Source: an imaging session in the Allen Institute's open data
# Two slow ways to wake a VIP cell: keep moving, or take the picture away

VIP interneurons of the visual cortex are known for switching on when a mouse runs and when an expected picture fails to appear. In this mouse both responses usually built up gradually. Brief steps barely stirred the cells. A real run recruited them over seconds, first in primary visual cortex (V1) and about a second and a half later in the neighbouring lateromedial area (LM). Their response to a missing picture was nearly absent when the pictures began, and took some twenty minutes to reach full size. Once grown, it drew on much the same cells that burst by themselves in front of a blank screen.

## The circuit and the experiment

VIP cells, named for the vasoactive intestinal peptide they contain, are inhibitory neurons concentrated in the upper cortical layers. Their main targets are somatostatin interneurons, which inhibit the dendrites of pyramidal cells and also inhibit VIP cells in return (Pfeffer et al., 2013). An active VIP cell therefore tends to release nearby pyramidal cells from inhibition. Earlier work shows that locomotion excites VIP cells (Fu et al., 2014) and that high-contrast patterns suppress many of them (Millman et al., 2020). Novel pictures drive them, whereas with familiar pictures their activity climbs in the gaps between presentations (Garrett et al., 2020).

Here 60 VIP cells carrying the calcium indicator GCaMP6f were imaged together for 75 minutes in one adult male mouse. V1 contributed 17 upper cells, about 150 µm deep, and 14 deeper cells at about 220 µm. LM contributed 19 and 10 at the same depths. Responses are given as percentages of resting fluorescence.

The mouse had been trained to report picture changes, but on this day it only watched, head fixed, free to move on a wheel and with no reward. For an hour a natural picture flashed for 0.25 s every 0.75 s. The picture changed 354 times, and 187 flashes were left out. The eight pictures were fairly new to the mouse, which had seen them in three earlier sessions. Five minutes of grey screen came before and after, and a short repeated film ended the session.

## Movement has to last, and V1 answers before LM

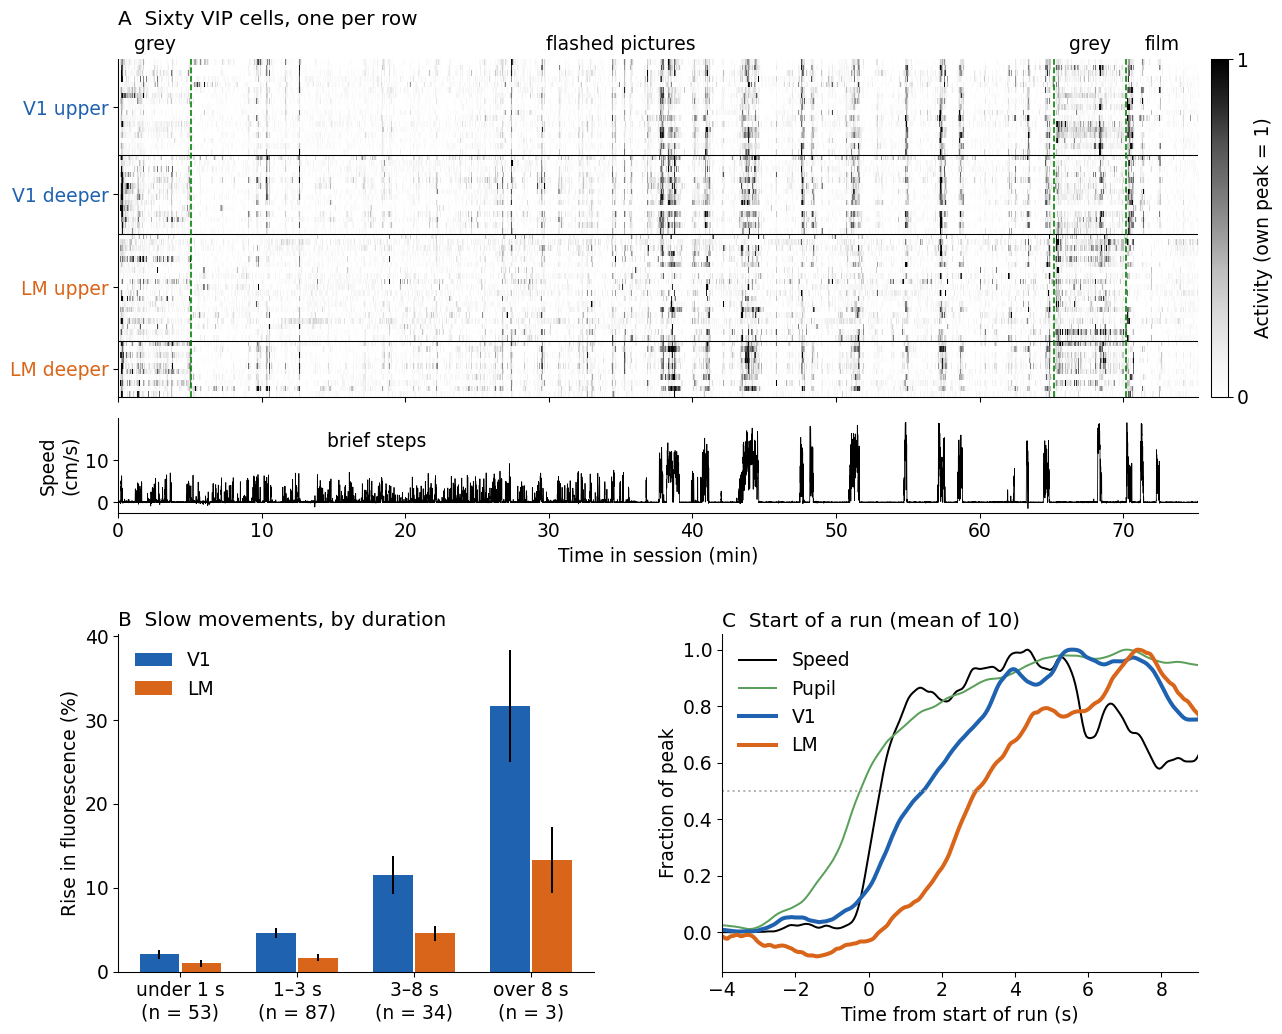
The mouse happened to supply a useful comparison (panel A). For the first 37 minutes it fidgeted, making 218 movements shorter than three seconds. Then it almost stopped fidgeting and instead made 16 runs, lasting 9 to 67 s, mostly with long rests between them. These runs raised activity in 55 of the 60 cells, by an average of 41% in V1 and 19% in LM. The surrounding tissue brightened by only 1 to 6%, so the signal belongs to the cells.

**Activity builds over seconds of movement.** During the fidgeting period, short and long movements had much the same average speed, 2 to 3 cm/s, yet their effects differed greatly (panel B). V1 cells rose by 2% for movements under a second, 5% for those of one to three seconds, and 11% for those of three to eight seconds. The three longest gave 32%, approaching the effect of a full run at three times the speed. Longer movements did reach higher peak speeds, so duration and vigour are not wholly separate.

V1 activity was predicted best by speed accumulated with a memory of about 1.5 s, and LM activity with about 3 s, though anything from 1.5 to 3 s served both nearly as well. The indicator is too quick to account for this, since strongly responding cells dimmed with a time constant of about 0.4 s after an omission.

Arousal may be the true cause. Pupil size predicted V1 activity slightly better than accumulated speed did, explaining 58% of the variance against 54%. But brief arousal was no more effective than a brief step. On 31 occasions the pupil briefly widened, by 18% on average, while the mouse stayed still, and V1 cells rose by only 1%. Other work links quick dilations to noradrenaline, and the long dilations of locomotion to sustained acetylcholine input (Reimer et al., 2016). A plausible reading is that these cells follow the sustained cholinergic state. Neither transmitter was measured here.

**LM joins late.** In ten runs that started from rest, the pupil was halfway to its peak 0.2 s before the run began, and speed was halfway about 0.35 s after (panel C). V1 cells reached their halfway point at 1.5 s and LM cells at about 3 s. LM was the later area in all ten runs, and the 95% interval for its average lag was 0.8 to 2.3 s. The lag held at both depths and among cells with responses of similar size. It shrank to 0.8 s in spiking inferred from the fluorescence, so its direction is firmer than its size.

Eye movements may supply part of V1's lead. Eight of the ten runs began within about a second of a quick shift of gaze. Shifts in one direction raised V1 cells, very unevenly but by 8% on average, and left LM cells unchanged. Twice during the fidgeting period, V1 leapt by over 90% within half a second of such a shift, so these cells can respond fast. Allowing for eye movements left a lag of about a second.

Individual cells also kept a rough order. Most of the 38 strong responders reached half height between 0.7 and 4.5 s, and their order in one half of the runs predicted that in the other (rank correlation 0.53).

Most upper LM cells hardly joined at all. Their median running response was 5%, against 25 to 34% in the other three groups. Some of these cells were dim, but relative to each cell's own range their running response was still less than half that of the others, while their omission response was ordinary.

A lag of a second is far too long for conduction between neighbouring areas. One guess is that both areas receive the same slowly rising drive, and that LM cells must overcome more inhibition before they respond. With one patch of each area, the difference could also belong to these particular patches.

## Pictures hold the cells down

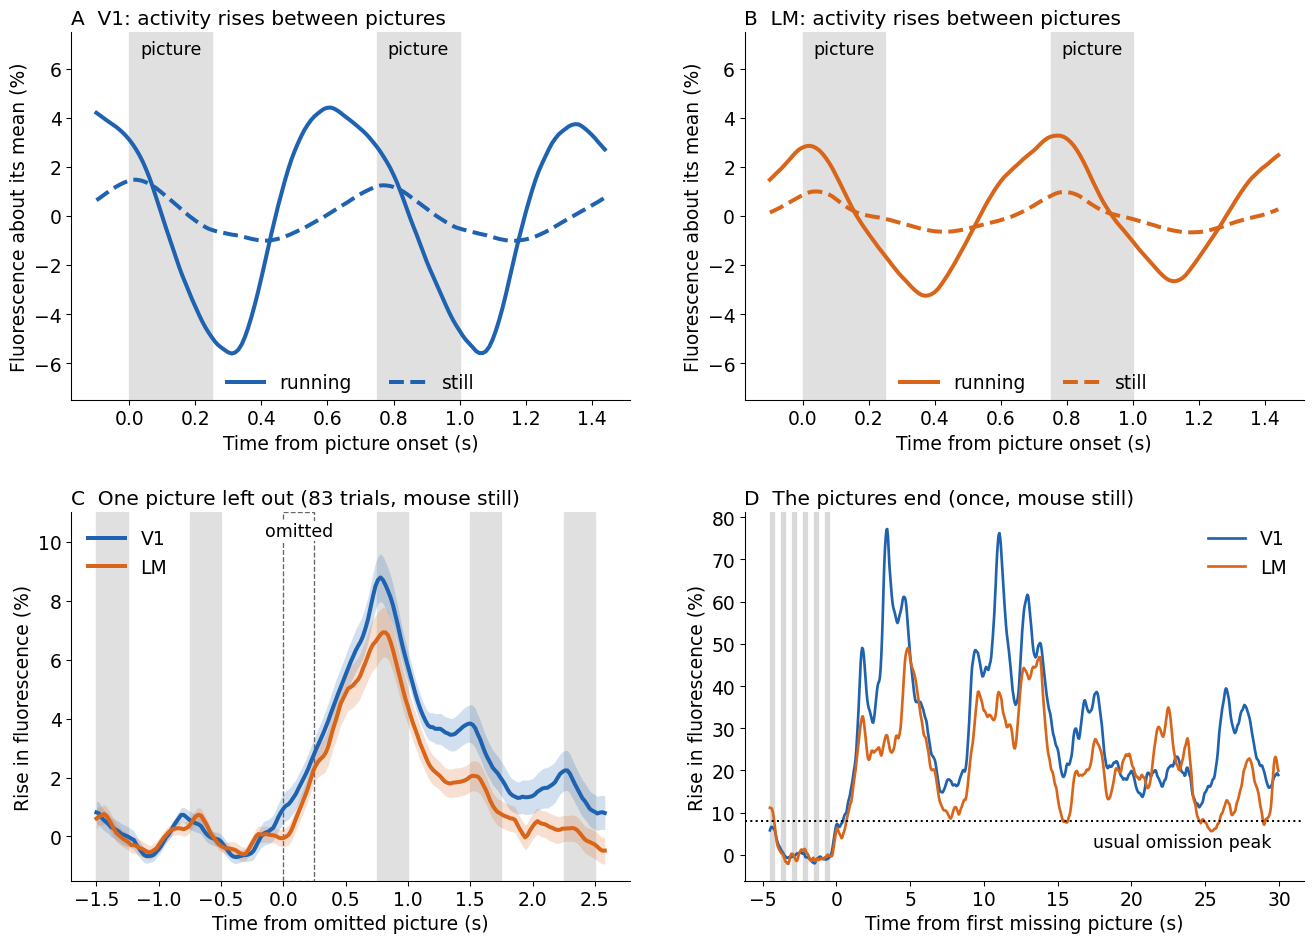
**Most cells are active between pictures, and running changes when.** After only three earlier sessions with these pictures, the population already showed the pattern described for familiar ones. Of 49 cells that followed the flash rhythm, 42 brightened during the grey gap and dimmed once the picture arrived. Only seven peaked during the picture or just after it.

In the still mouse this looked like anticipation, because activity climbed right up to the next picture (dashed lines, panels A and B). Running enlarged the swing more than fourfold in both areas, and in V1 it also changed the timing. The cycle moved earlier in 20 of the 21 gap-active V1 cells, by a median of 107 ms. Their inferred spiking now peaked about 0.24 s after the picture vanished, and had fallen by half before the next one appeared. LM cells shifted by only 29 ms, which was not reliable.

A signal that simply timed the next picture should not fade before that picture arrives. The early peak fits a rebound from inhibition better: with more background excitation, a cell may escape sooner after each picture. The wide pupil of a running mouse also admits more light, which could sharpen a response to the picture's disappearance.

**An omission prolongs the climb until the next picture cuts it short.** When a flash was left out, 49 of the 60 cells became more active and one became less so. The count was 47 when only the 83 omissions in a still mouse were considered. The population climbed steadily to about 8% and turned down as soon as the next picture appeared (panel C). Among 33 clear responders, deeper cells reached half height sooner than upper ones, at roughly 0.3 s against 0.4 s. That difference came mainly from V1.

The end of the hour showed how far the climb can go (panel D). No further picture came, and the population rose to about 55% within five seconds, seven times the usual omission peak and comparable to a run. The wheel was still and the pupil changed little. A second wave followed at about 11 s, and within half a minute most of the surge had gone. This happened only once, and an unexpected ending is itself a surprise.

The lasting effect of a blank screen was much smaller. In the still mouse the cells sat 12% above their resting floor on the grey screen, 3% above it during flashes and 2% above it during the film. Of the 60 cells, 56 were more active on grey than during flashes, although the pupil was slightly smaller on grey.

The simplest account is that each picture inhibits VIP cells, perhaps through somatostatin cells. An ordinary gap shows the first half second of their recovery, and a single omission brings them almost back to their grey-screen level. The closing surge far overshot that level, which suggests an added rebound. Electrical recordings in this task likewise found that visual cortical firing ramps through an omission without interruption (Nitzan and Buzsáki, 2025).

## The omission response has to grow

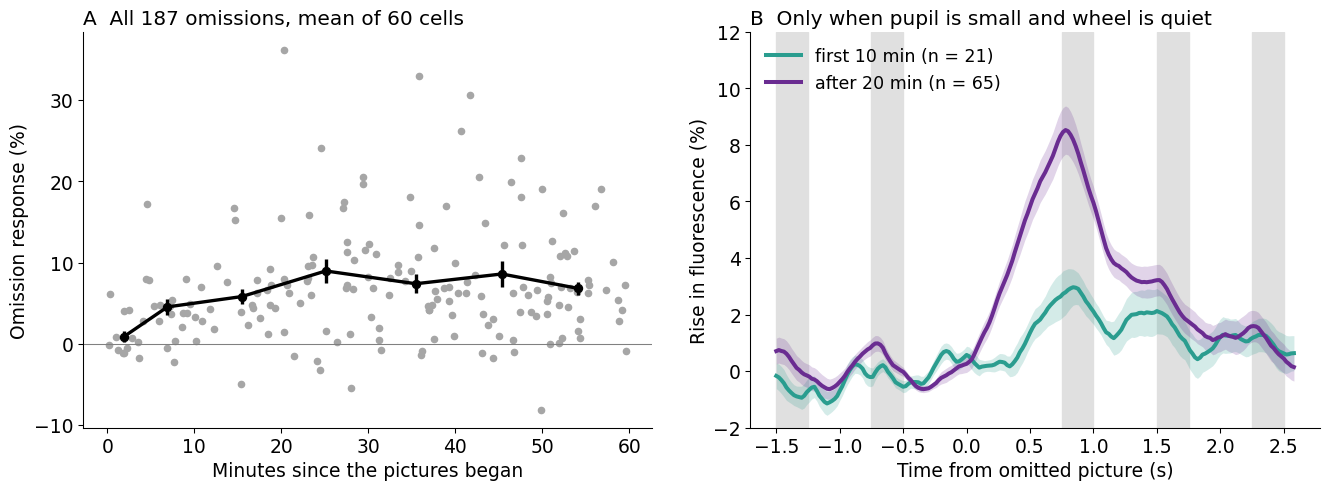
**The cells barely answered the first omissions of the day.** Measured just before the next picture, the response averaged 0.9% for the 12 omissions of the first four minutes. It averaged 3.1% over the first ten minutes and 7.9% from the twentieth minute onward, with no further growth in the second half hour (panel A). The later response was the larger in 51 of the 60 cells. The swing between ordinary flashes doubled over the same period. Omissions were not new to this mouse, which had met them in twelve earlier sessions.

Running does not explain the growth, which was complete before the first real run. Among omissions with a small pupil and a quiet wheel, the contrast was even sharper: 1.6% early against 7.2% late (panel B). Nor had the cells simply become easier to see or to excite. Their resting brightness changed by about 1%. Their response to short movements stayed flat, at 5.4%, 3.7% and 5.3% in three successive stretches of the first 35 minutes.

A fixed recovery from inhibition cannot be the whole account, because something changes over hundreds of flashes. The inhibition left by each picture may wear off faster as its source adapts. Alternatively, the pictures may become familiar again each day, or the circuit may relearn the rhythm. This session cannot choose among these guesses. It does show that the strength of the omission response, often used to compare days of learning, can change severalfold within one sitting.

## On a blank screen, the omission cells burst by themselves

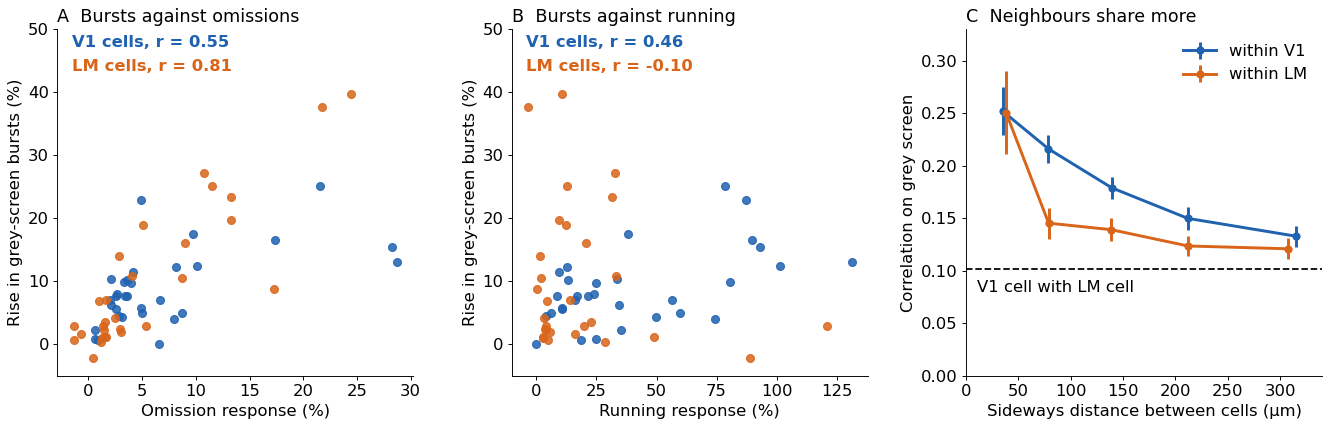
**Spontaneous bursts resemble the omission response.** With the screen grey and the mouse still, the population produced 51 brief bursts in under seven minutes. Independent cells would have produced about three. The average burst lasted about 0.65 s at half height and reached 9%, close to the size of an omission response. During the flashes, away from omissions, bursts fell from 7.6 to 2.3 per minute. They showed no sign of being moments of arousal. The pupil narrowed by about 4% around them, compared with 1% at other still moments.

Cells that rose most in these bursts also rose most after omissions in the still mouse, with a rank correlation of 0.77 across all 60 (panel A). The correlation remained 0.66 after allowing for some cells having larger signals than others. It was also 0.66 for the 18 bursts that occurred before the day's first picture, so the pattern was in place before the omission response grew. The match was not special to bursts: a cell's overall fluctuation on grey predicted its omission response just as well (0.83).

A cell's running response said little about its part in the bursts (0.16; panel B). This separation came chiefly from LM, where bursts matched omissions closely (0.81) and running not at all (−0.10). In V1 they matched both moderately (0.55 and 0.46).

An omission therefore seems to release the cells that are active anyway when nothing is on the screen. In LM, running favours different cells. The VIP class contains several molecular subtypes, which could underlie this division, but the recording does not identify them.

**Neighbours share more, on top of a signal common to both areas.** On the grey screen, the second-to-second fluctuations of V1 cells less than 100 µm apart correlated at 0.23. Cells more than 250 µm apart correlated at 0.13, little more than the 0.10 between a V1 cell and an LM cell (panel C). The V1 gradient survived a stricter removal of background light and also appeared in inferred spiking. It was weaker between cells at different depths, so shared local background may contribute some of it.

LM's gradient was shallower, but became clear once slow drifts were set aside (0.19 for near pairs against 0.10 for far ones). LM also contained one striking knot of five deeper cells, all within about 120 µm of each other. They correlated at 0.47 among themselves and at 0.10 with the other cells at their depth.

Pairs that fluctuated together on grey also tended to do so during flashes and during running, once the average picture response was set aside. The pairwise patterns correlated at 0.60 and 0.50. A widespread input combined with stable local inputs would produce this arrangement. It would let VIP cells lift inhibition somewhat more in one small patch of cortex than in the next.

## A minority still answers the pictures

**Eight cells responded when the picture changed.** Seven were in V1, six of them at the upper depth; a looser criterion gave 15 cells. The response was small and brief. Cells picked on half of the changes rose by 2 to 3% on the other half, and the second flash of the new picture drew no extra rise. The change response persisted in the still mouse. These eight tended to be weak omission cells (a median of 1.9% against 4.4% for the rest). Running excited them, but not reliably more than other V1 cells.

Picture identity mattered too. Fifteen of the 60 cells responded differently to flashes of different pictures, and in about 40 the sustained level depended on which picture was being repeated. In the still mouse, that level ranged from 0.2% to 6.4% for the V1 population, with no matching difference in pupil size. Each picture probably delivers its own mix of excitation and inhibition to a patch of cortex. In a few cells the excitation may win for one flash, before it adapts. These cells may be what remains of the response to novel pictures, though that would need the same cells followed across days.

## What the circuit appears to do

In this one passive mouse, VIP cells were held down by pictures, lifted strongly by seconds of movement and lifted about a third as much by a steadily empty screen. If these cells act on somatostatin cells as they do elsewhere, a passing step or a half-second gap should loosen the inhibition of pyramidal cells only slightly. A blank screen should loosen it moderately, and a long run strongly, in V1 before LM. Those downstream effects are predictions, since only VIP cells were recorded, and other work finds that running can also raise somatostatin responses to large stimuli (Dipoppa et al., 2018).

